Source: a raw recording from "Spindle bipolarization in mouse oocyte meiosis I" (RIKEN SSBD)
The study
Mouse oocytes must build a two-poled spindle without centrosomes. The authors study how they do so, testing the roles of kinetochores and of Prc1, a protein that crosslinks antiparallel microtubules, and comparing meiosis I with meiosis II.

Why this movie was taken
It is one of a collection of live recordings of oocytes with increased levels of Prc1, alongside controls; it was not chosen for what it shows and may be uneventful. How Prc1 was raised is not stated, and Prc1 itself is not shown. Left panel: EGFP-Map4 (microtubules, green) and H2B-mCherry (chromosomes, magenta), confocal, maximum projection of 11 planes 4 µm apart, so depth is lost. Right panel: transmitted light, middle plane only. 148 frames about 5.01 min apart, 0 to 736.4 min; 0.119 µm per pixel, field 53 µm. The stage at the first frame is not recorded. Whole-field jumps are probably the microscope re-centring. Images are smoothed, gamma 0.8, with fixed contrast per channel for this movie alone, so brightness cannot be compared between movies and a weak channel can show mostly background. Bleaching is uncorrected; 22 missing frames are black.

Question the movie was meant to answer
How do the spindle and chromosomes behave over time in an oocyte with increased Prc1, compared with controls?

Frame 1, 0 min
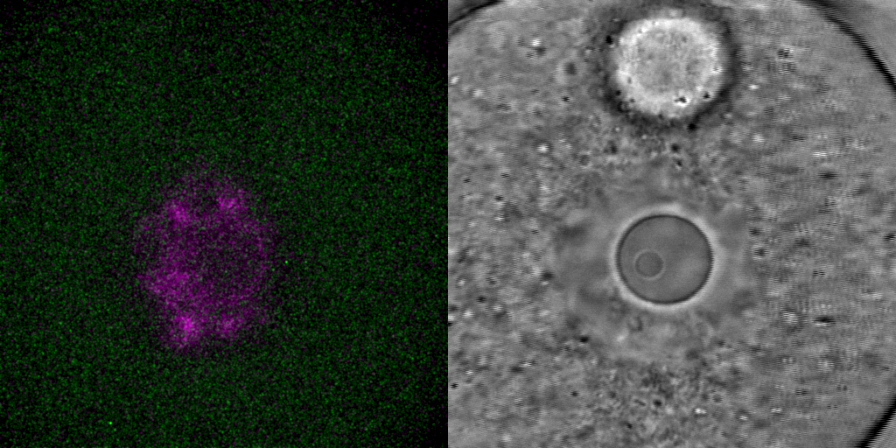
This is a mouse oocyte just before or at the start of meiosis I. It arrests in prophase with its chromosomes inside a large nucleus, the germinal vesicle; when Cdk1 activates, the envelope breaks down and microtubules grow around the chromosomes. Without centrosomes, acentriolar organizing centres and motors must sort a ball of microtubules into two poles over hours. In other work, Prc1 bundles antiparallel microtubules, and kinetochores help recruit it, supporting bipolarity. Raising Prc1 tests whether extra crosslinking speeds, stabilises or distorts this sorting, and whether chromosomes still align and segregate.

Here the oocyte still looks like a germinal-vesicle-stage cell. A nucleolus about 11 µm across, with an apparent vacuole inside, sits within a smooth, organelle-poor zone, and H2B fills a region of roughly 16 by 23 µm around it, with several brighter chromatin patches rather than separate condensed bivalents. The envelope itself is not sharply resolved, so breakdown could be imminent. EGFP-Map4 is weak and spread through the cytoplasm without a spindle or clear aster, so spindle assembly has not visibly begun, although faint microtubules could be lost in noise. The bright sphere near the cortex is probably an oil droplet left by microinjection.

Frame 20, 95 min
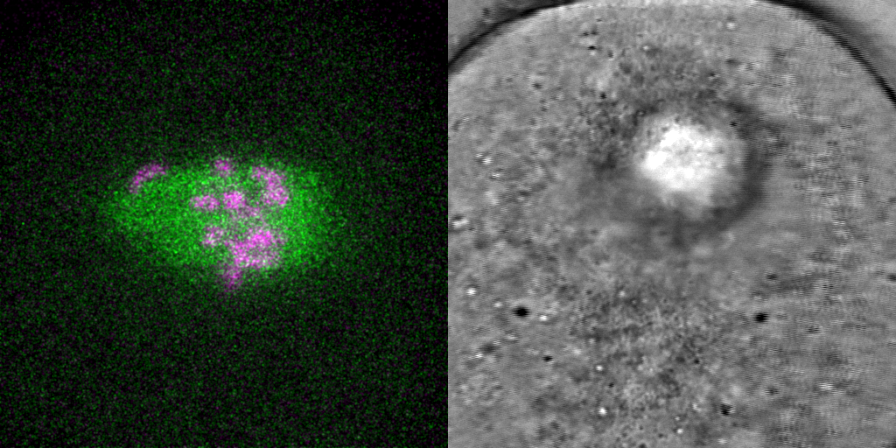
The oocyte has left prophase and quickly built an elongated microtubule array. By 25–30 min Map4 marked two foci, probably microtubule-organizing centres, on opposite sides of the chromatin while the nucleolus was still present. By 40 min the nucleolus was no longer visible and H2B was drawing into a cluster between the foci, so the envelope probably broke down at about 35–40 min. The large rise in microtubules came after 50 min and was mostly complete by 75 min, consistent with Cdk1 activity and chromosome-driven nucleation.

The array is now about 28 by 14 µm, tapering at one end, and it never passed through a ball. In a control oocyte from the same study, the microtubules stay a nearly round mass about 21 µm across, with chromosomes spread around its rim, for over three hours after breakdown. Elongation is therefore early here. Extra Prc1 may promote it by crosslinking antiparallel microtubules, but the foci differ too: two lie opposite each other here, whereas the control has several patches, mostly along one side of its nucleus. The preplaced foci could set the axis, and stable bipolarity is not yet shown.

The chromosomes are separating into distinct bodies but remain scattered; one has stayed near the tapered end since 80 min, so alignment lags behind elongation.

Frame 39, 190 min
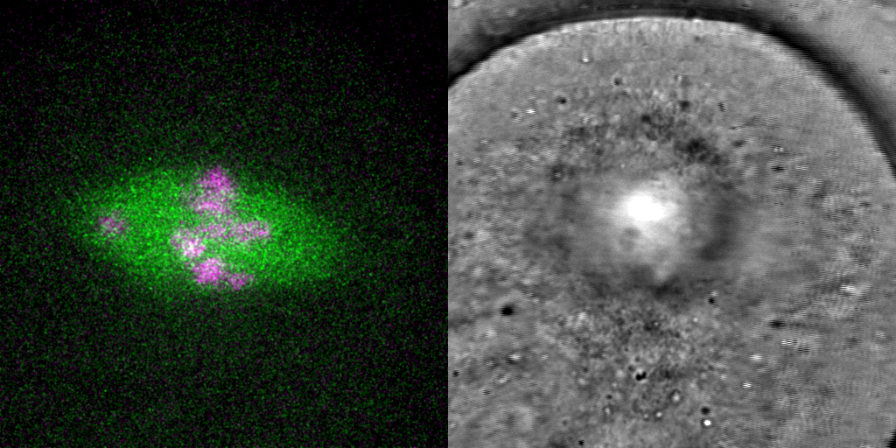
The microtubule array has matured into a two-ended spindle, while the chromosomes gather at its middle without completing alignment. Through about 165 min one end stayed blunt as the other tapered. By 190 min both narrow, and Map4 spans about 33 by 15 µm. This supports the earlier reading of a persistent axis: roughly 150 min after envelope breakdown, the array has lengthened along it rather than collapsing back into a ball. Outward sliding by kinesin-5, which drives this elongation in other mouse oocytes (PMC12457643), plus pole focusing probably does this, with extra Prc1 perhaps stabilising antiparallel overlaps. A control oocyte of the same age is still a nearly round ball with chromosomes around its rim, so this oocyte is well ahead, but one pair of cells cannot assign the cause.

Congression is uneven. The outlying chromosome was drawn into a thin strand along the spindle edge at 110–125 min, suggesting a bivalent under pulling force. At 140 min many chromosomes formed a column, with a second group toward the blunt end, which then largely merged. At 175 min the outlier lay toward that end; at 190 min one is near the opposite pole, so some chromosomes probably still make excursions on unstable attachments. No anaphase is visible.

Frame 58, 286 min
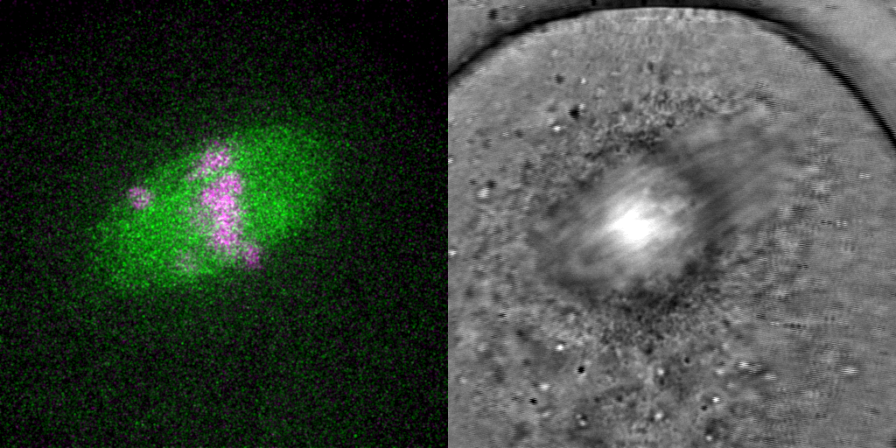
The spindle keeps its two ends while most bivalents settle into a metaphase-like plate, now roughly four hours after envelope breakdown. The spindle first went on lengthening, to about 34–35 µm at 215–220 min, then shortened to about 31 µm by 286 min as its tapered ends became broader, nearer the barrel shape usual in mouse meiosis I. This may reflect remodelling at the poles, although tilt in depth could contribute. The long axis turns by about 35°, mostly after 220 min. The plate region lies about 24–25 µm from the cortex, only slightly closer than at 190 min, so migration is not yet clear.

Congression remains irregular. One chromosome reached a pole tip at 220 min, and at 240 min several bodies were drawn out along the axis, probably bivalents under opposing kinetochore pulls. At 255 min they looked rounder and spread around the middle; by 286 min most form a column across the axis. One clear outlier sits at the spindle edge, with a fainter body in the same half, perhaps incorrectly attached, which could sustain checkpoint signalling. No homologue separation is visible, so extra Prc1 has not prevented substantial alignment here.

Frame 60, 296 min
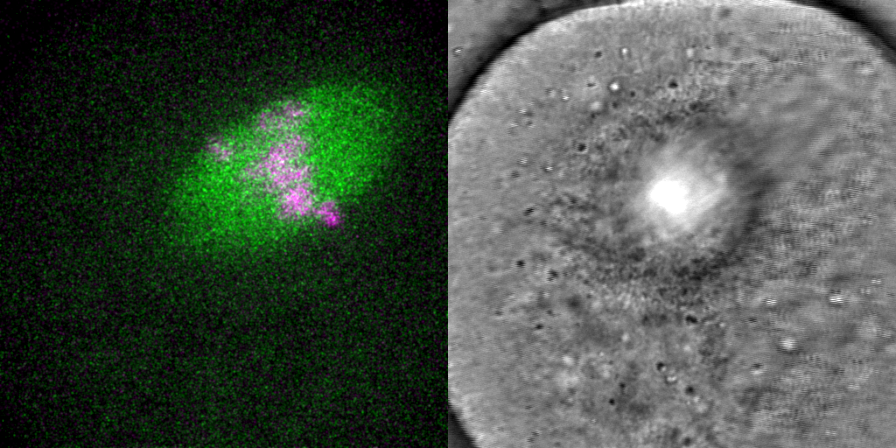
The oocyte remains in prometaphase-like meiosis I, with the spindle holding its two-ended shape while bivalents keep adjusting around its middle. Map4 still spans about 31 by 15 µm on much the same axis, so the microtubule framework is steadier than the chromosomes on it.

The outlying chromosome comes about 2 µm closer to the main group, mostly by 291 min, but still lies some 7 µm away at the spindle edge. This probably reflects weak or changing kinetochore attachment, although projection hides movement in depth. Another body sits toward the opposite half at 291 min and is no longer distinct at 296 min. The column looks looser and more ragged than at 286 min, so that alignment was not a settled plate. One bivalent still protrudes at its far edge. No homologues separate.

The cell outline shifts along with the spindle, so the displacement is not evidence of migration to the cortex.

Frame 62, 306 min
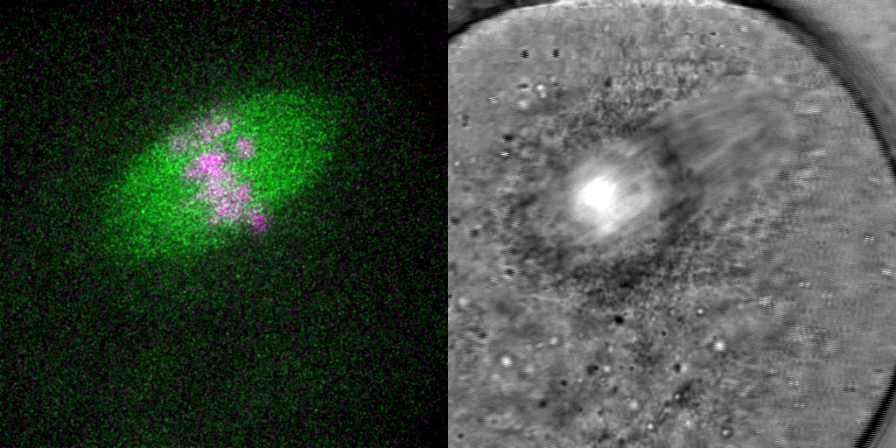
The oocyte is still correcting chromosome positions in meiosis I, and the outlying bivalent is now rejoining the others. It comes about 3 µm closer to the column in 10 minutes, lying next to the group at the spindle edge by 301 min and blending into it by 306 min. This gradual approach suggests its kinetochores have gained attachments that draw it toward the equator, perhaps helped by motors on the chromosome arms, though depth is lost.

Alignment does not become complete: a separate body appears at 301 min in the opposite half and is clearer at 306 min, about 4 µm from the column. It may be the one lost from view at 296 min, or another bivalent pulled out by unstable attachments. The far-edge bivalent still protrudes.

The spindle stays about 32 by 15 µm on the same axis, and one half now shows as an organelle-poor, fibrous zone in transmitted light. It shifts with the cell outline, so migration is still not evident, and no homologues separate.

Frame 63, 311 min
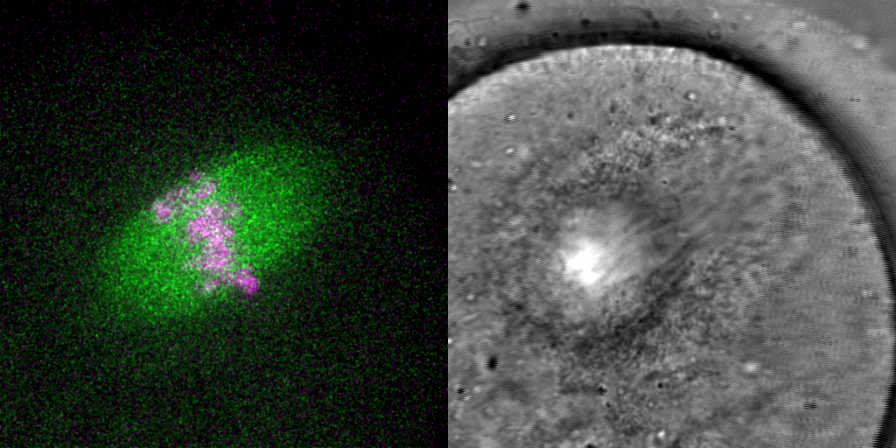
The oocyte is still in prometaphase, with a stable spindle on which bivalents change position rather than settling. The body that had strayed about 4–5 µm into one half is now fainter and roughly 1 µm nearer the column, partly merging with it, as expected if its kinetochores gained balancing attachments, although a move in depth would also dim it.

At the other side of the plate, a bivalent that was a dim patch stands out more clearly, about 1 µm farther toward the opposite pole. It forms the end of a loose chain along the spindle edge, so the group joined by the earlier outlier has not been built into a tight plate. The far-edge bivalent still protrudes.

Map4 covers about 30 by 15 µm on the same axis. Excess Prc1 may help hold this framework, but a control oocyte from the same study also has a two-ended spindle, about 31 µm long, at this age, so holding two ends at this stage is not peculiar to extra Prc1. The spindle and cell outline shift together, so this is not migration, and no homologues separate.

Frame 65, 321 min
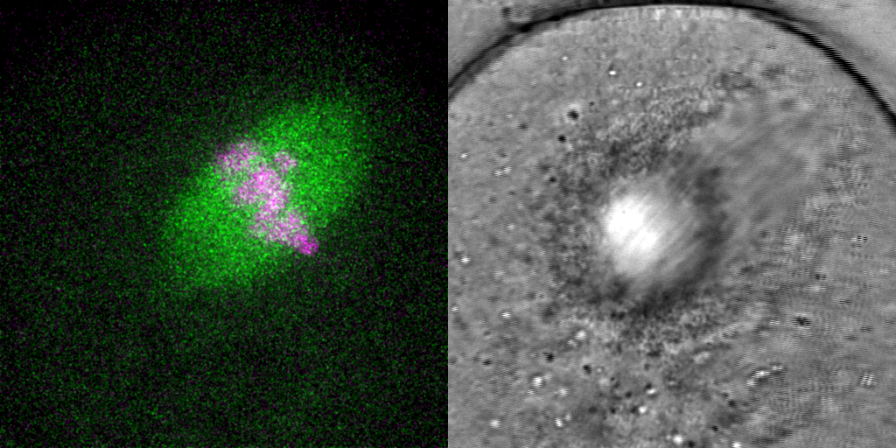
The oocyte is drawing most bivalents back into a tighter, more plate-like group, although it is still correcting at least one. The bivalent at the end of the spindle-edge chain remains distinct at 316 min, then merges with its neighbours by 321 min. The far-edge bivalent now abuts the column rather than standing off on a neck. Kinetochores in these bivalents probably gained better-balanced pulls, though overlap in projection could exaggerate the merging.

A body in the opposite half goes the other way: it forms a shoulder on the column at 316 min and a separate spot about 3 µm away at 321 min. If it is the same bivalent that seemed to be returning at 311 min, that recovery was not stable.

The spindle keeps its size and two ends but turns by roughly 10°. The plate turns with it by 316 min and is partly back by 321 min, so the two are coupled loosely enough for bivalents to shift along the microtubules. The large displacement matches that of the cell outline, so it is not cortical migration. No homologues separate.

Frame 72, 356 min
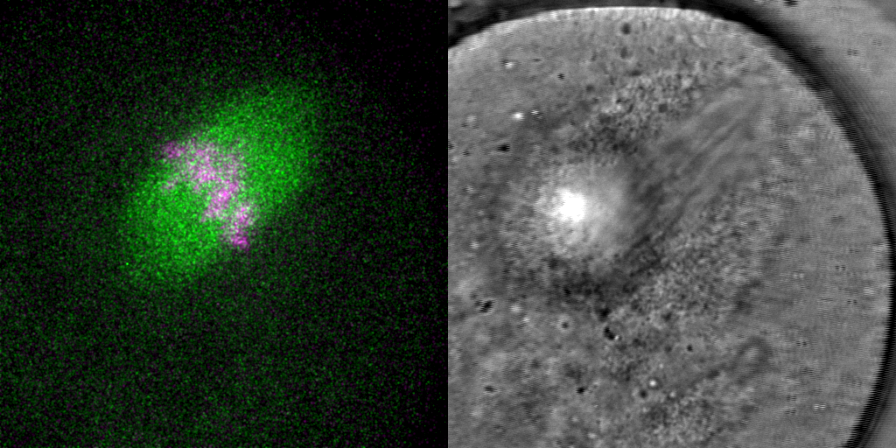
The oocyte briefly gathers its bivalents into the tightest plate of the last hour, then fails to hold it. The body that had separated by 321 min is back as a shoulder on the column at 326 min. By 331 min nearly all chromosomes form one narrow band across the spindle, so its kinetochores had probably gained balanced pulls. From 341 min the band loosens, and at 346 min a gap separates two groups along the equator. By 356 min the gap has partly closed, but the upper group is spread about 6–7 µm along the axis, and bivalents at both ends of the plate stand slightly apart.

The gap runs across the plate rather than between the poles, so this is not anaphase. More likely, attachments are still turning over about five hours after envelope breakdown.

The spindle is about 29 by 15 µm, continuing a slow shortening from its greatest length near 220 min. Its fibrous half, flanked by organelle-rich cytoplasm, remains roughly 6–7 µm from the cortex, and the plate stays about 22 µm from it, so migration is not evident in this interval.

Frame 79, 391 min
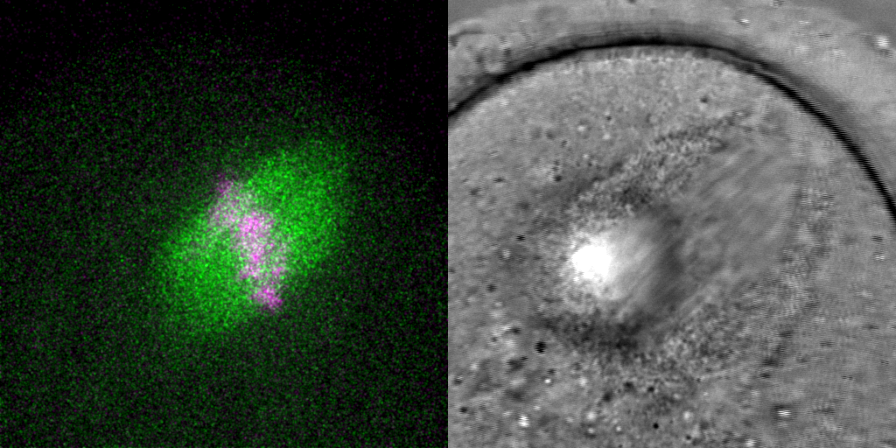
The oocyte spends this half hour loosening and then regathering its plate, so chromosome attachment is still being corrected almost six hours after envelope breakdown. By 366 min a thin H2B strand reaches roughly 5–6 µm from the plate toward the inner pole, the one farther from the cortex. It is probably a bivalent stretched by kinetochore pull. The strand fades from 371 min and is no longer distinct at 391 min. The bivalent at the plate edge also detaches by 366 min, stays apart at 371 min, then closes up and abuts the column by 391 min. Most chromosomes form a denser column from 386 min, although overlap in projection may add to this.

The column now tilts about 15–20° from its earlier, nearly perpendicular orientation, whereas the spindle axis barely turns. Bivalents therefore probably shifted at different rates along the microtubules. The spindle is now about 28 µm long, roughly a fifth shorter than at 220 min, so the framework is persistent but not constant. A control spindle instead lengthens to about 33–34 µm over the same age, so the shortening may be a feature of this oocyte, although tilt in depth could add to it. The plate lies about 20–21 µm from the outer cortex, 1–2 µm nearer than at 356 min, a first hint of slow migration. No homologues separate.

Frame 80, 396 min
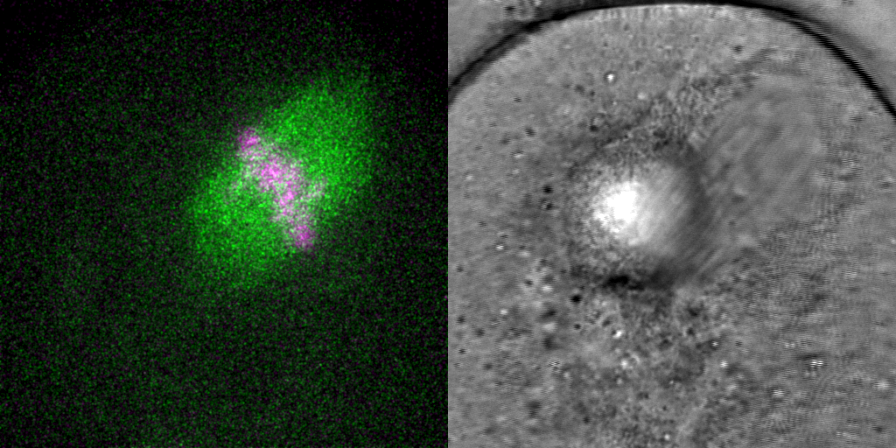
The oocyte keeps its bivalents gathered across the middle of the spindle and brings the plate a little closer to perpendicular, partly correcting the tilt seen at 391 min. The column swings by roughly 5–8° while the Map4 axis stays nearly fixed. Bivalents have therefore probably slid by different amounts along the microtubules, although 3D tilt could add to this. The bivalent at one plate edge now runs more continuously into the column, and both ends remain occupied by distinct bodies.

Alignment is still imperfect: faint H2B remains about 3 µm from the column toward the outer pole, perhaps a bivalent with unbalanced kinetochore pulls, but a similar shoulder was there five minutes earlier, so this is not a new excursion. The spindle keeps its length, and its shift matches that of the cell outline, so cortical migration is not shown. No homologues separate.

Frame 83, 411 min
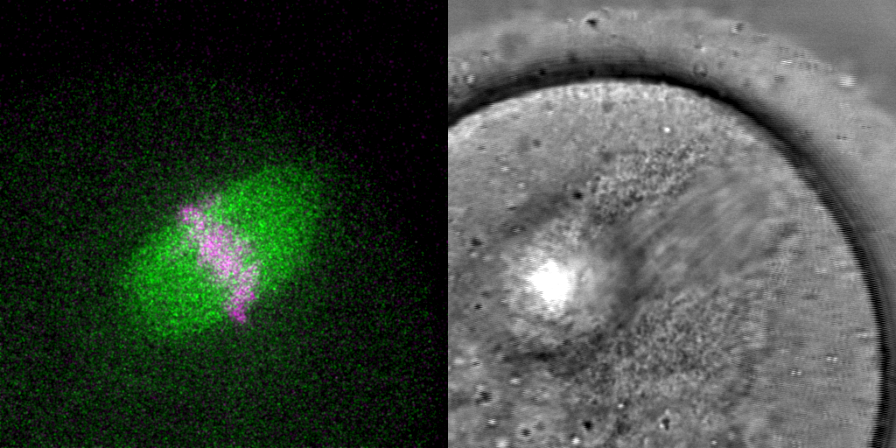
The oocyte is still holding a metaphase-like plate rather than separating homologues, and its last visible stray chromatin joins the group. The H2B shoulder about 3 µm toward the outer pole at 396 min is gone as a separate feature by 401 min, so that bivalent probably gained more balanced kinetochore pulls, though movement in depth could also hide it. At 406 min the middle of the plate bulges toward the outer pole, then narrows again by 411 min. This suggests small oscillations of attached bivalents rather than new escapes, and distinct bodies still occupy both ends of the plate.

The Map4 axis turns by roughly 10° while spindle length stays near 28 µm. The plate swings about 12° the same way by 401 min, then most of the way back, so by 411 min its tilt has fallen to under 10° and it lies more squarely across the spindle.

Organelle-rich cytoplasm now clearly flanks the fibrous outer half, whose tip remains a few micrometres from the cortex. The large shift carries the cell outline too, but measured from that outline the plate is about 19 µm from the outer cortex, against about 22 µm at 356 min. This fits slow migration, with the caution that focus has changed.

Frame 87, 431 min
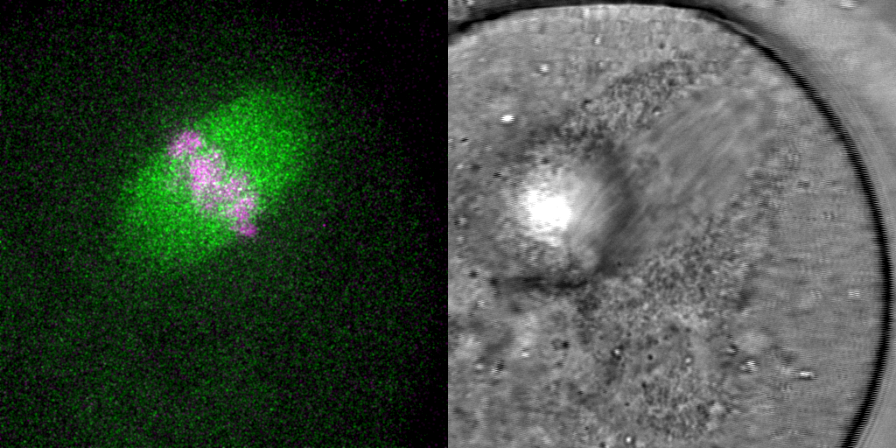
The oocyte opens its plate again and then partly closes it, so the gathering at 411 min was not stable; attachments are probably still turning over more than six hours after envelope breakdown. By 416 min a faint H2B body sits about 4 µm from the column on the outer-pole side, and a gap sets off the bivalents at one plate edge. At 421 min an arm reaches from this edge group toward the same pole, making the plate forked. By 426 min the gap narrows and the displaced chromatin blends in, leaving a knobbly column about 13 µm long at 431 min. Bivalents near this edge were probably pulled poleward by unbalanced kinetochore forces and then rebalanced, though overlap in depth could hide some separation.

All the displaced chromatin moves toward one pole, without a matching set moving the other way, so this is not anaphase. The plate turns by roughly 10° and the spindle by only about 4°, which brings the plate almost perpendicular to the axis. The plate stays about 19 µm from the outer cortex, so the approach seen since 356 min makes no clear progress in these 20 minutes.

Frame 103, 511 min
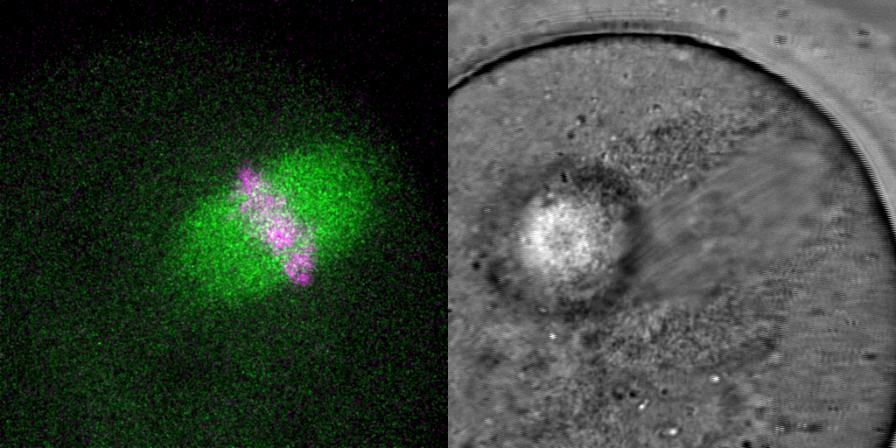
The oocyte gathers its bivalents into a straight, compact plate nearly perpendicular to the spindle, but only after another excursion. The plate narrows by 446 min, then its edges become ragged. By 486 min one body near a plate edge lies about 4–5 µm toward the outer pole. It is drawing back at 496 min and no longer distinct at 511 min, when the plate is about 14–15 µm long. Its kinetochores probably lost balanced pulls, then regained them. This fits continued attachment correction almost eight hours after envelope breakdown, and checkpoint signalling may still delay anaphase. No homologues separate, whereas a control oocyte from the same study began anaphase about seven hours after breakdown.

The spindle is probably migrating slowly. The plate comes from about 19 to 17 µm from the outer cortex, continuing an approach from about 22 µm at 356 min, and the outer pole is only a few micrometres from the cortex. In other work, actin nucleated by formin-2 drives this migration (PMC6959240). The plate also moves away from the oil droplet, from roughly 13–14 to 18 µm, but that is more than the cortical approach, so the droplet probably shifts inward as well. Focus changes could add to either.

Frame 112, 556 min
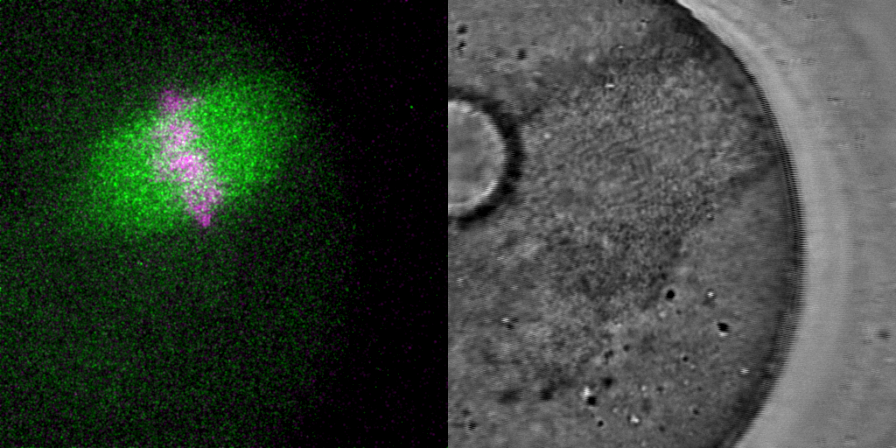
The oocyte now holds its metaphase-like plate with only small departures, about 8.5 hours after envelope breakdown. At 521–526 min the plate bends and one edge group sits slightly apart behind a notch. By 541–551 min these bivalents are again in line, and no body strays far toward a pole. Kinetochore pulls are probably better balanced than at 486 min. At 556 min the plate is broader and knobbier, but focus also changed, so this need not be loosening. Homologues stay together, perhaps under continuing checkpoint signalling; a control oocyte separated them about an hour and a half earlier after breakdown than this, although timing varies between oocytes.

The spindle turns only about 3–5° and the plate about 10°, so the plate goes from leaning slightly one way to lying squarely across the axis. The spindle's outer half looks blunter by 551 min, with a thin layer of cytoplasm still separating it from the cortex.

Slow migration probably continues: the plate is about 16–17 µm from the outer cortex at 526–541 min, against about 17 µm at 511 min, though the change is close to the measurement error. The plate lies much farther from the oil droplet (about 22 µm at 551 min), so the droplet itself probably moves inward.

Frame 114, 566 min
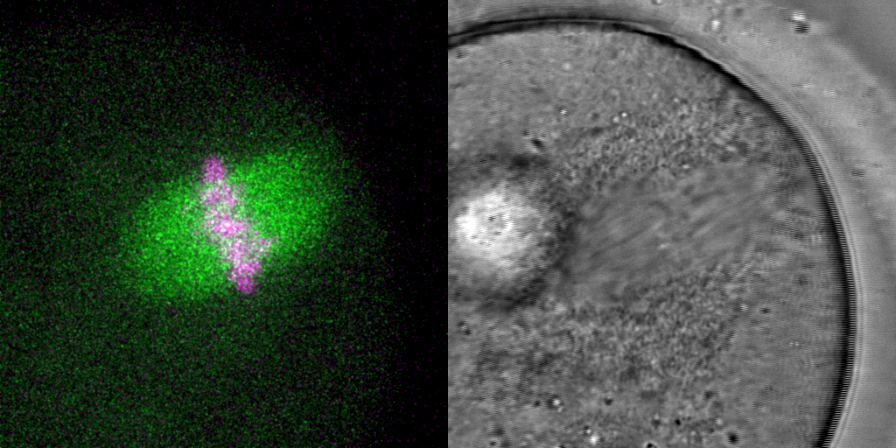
The oocyte is still in metaphase-like meiosis I, with homologues together, and one part of its plate is again being pulled slightly toward the outer pole. The plate stays about 16 µm long with much the same tilt. Near one edge, a shoulder on its outer side grows to roughly 4 µm by 561 min and is still there at 566 min. A bivalent there probably has briefly unbalanced kinetochore pulls. With no matching shift toward the inner pole, this is not anaphase onset.

The spindle now shows in transmitted light as a striated, organelle-poor body because focus has reached it. It matches the full Map4 span, about 28 µm, rather than only the outer half noted earlier. The striations probably reflect microtubule bundles; a control spindle shows similar ones, so they are not in themselves a sign of extra Prc1. The inner end lies close to the oil droplet, which could limit movement that way. The plate is about 17 µm from the outer cortex, no nearer than at 541 min, so its slow approach does not advance here.

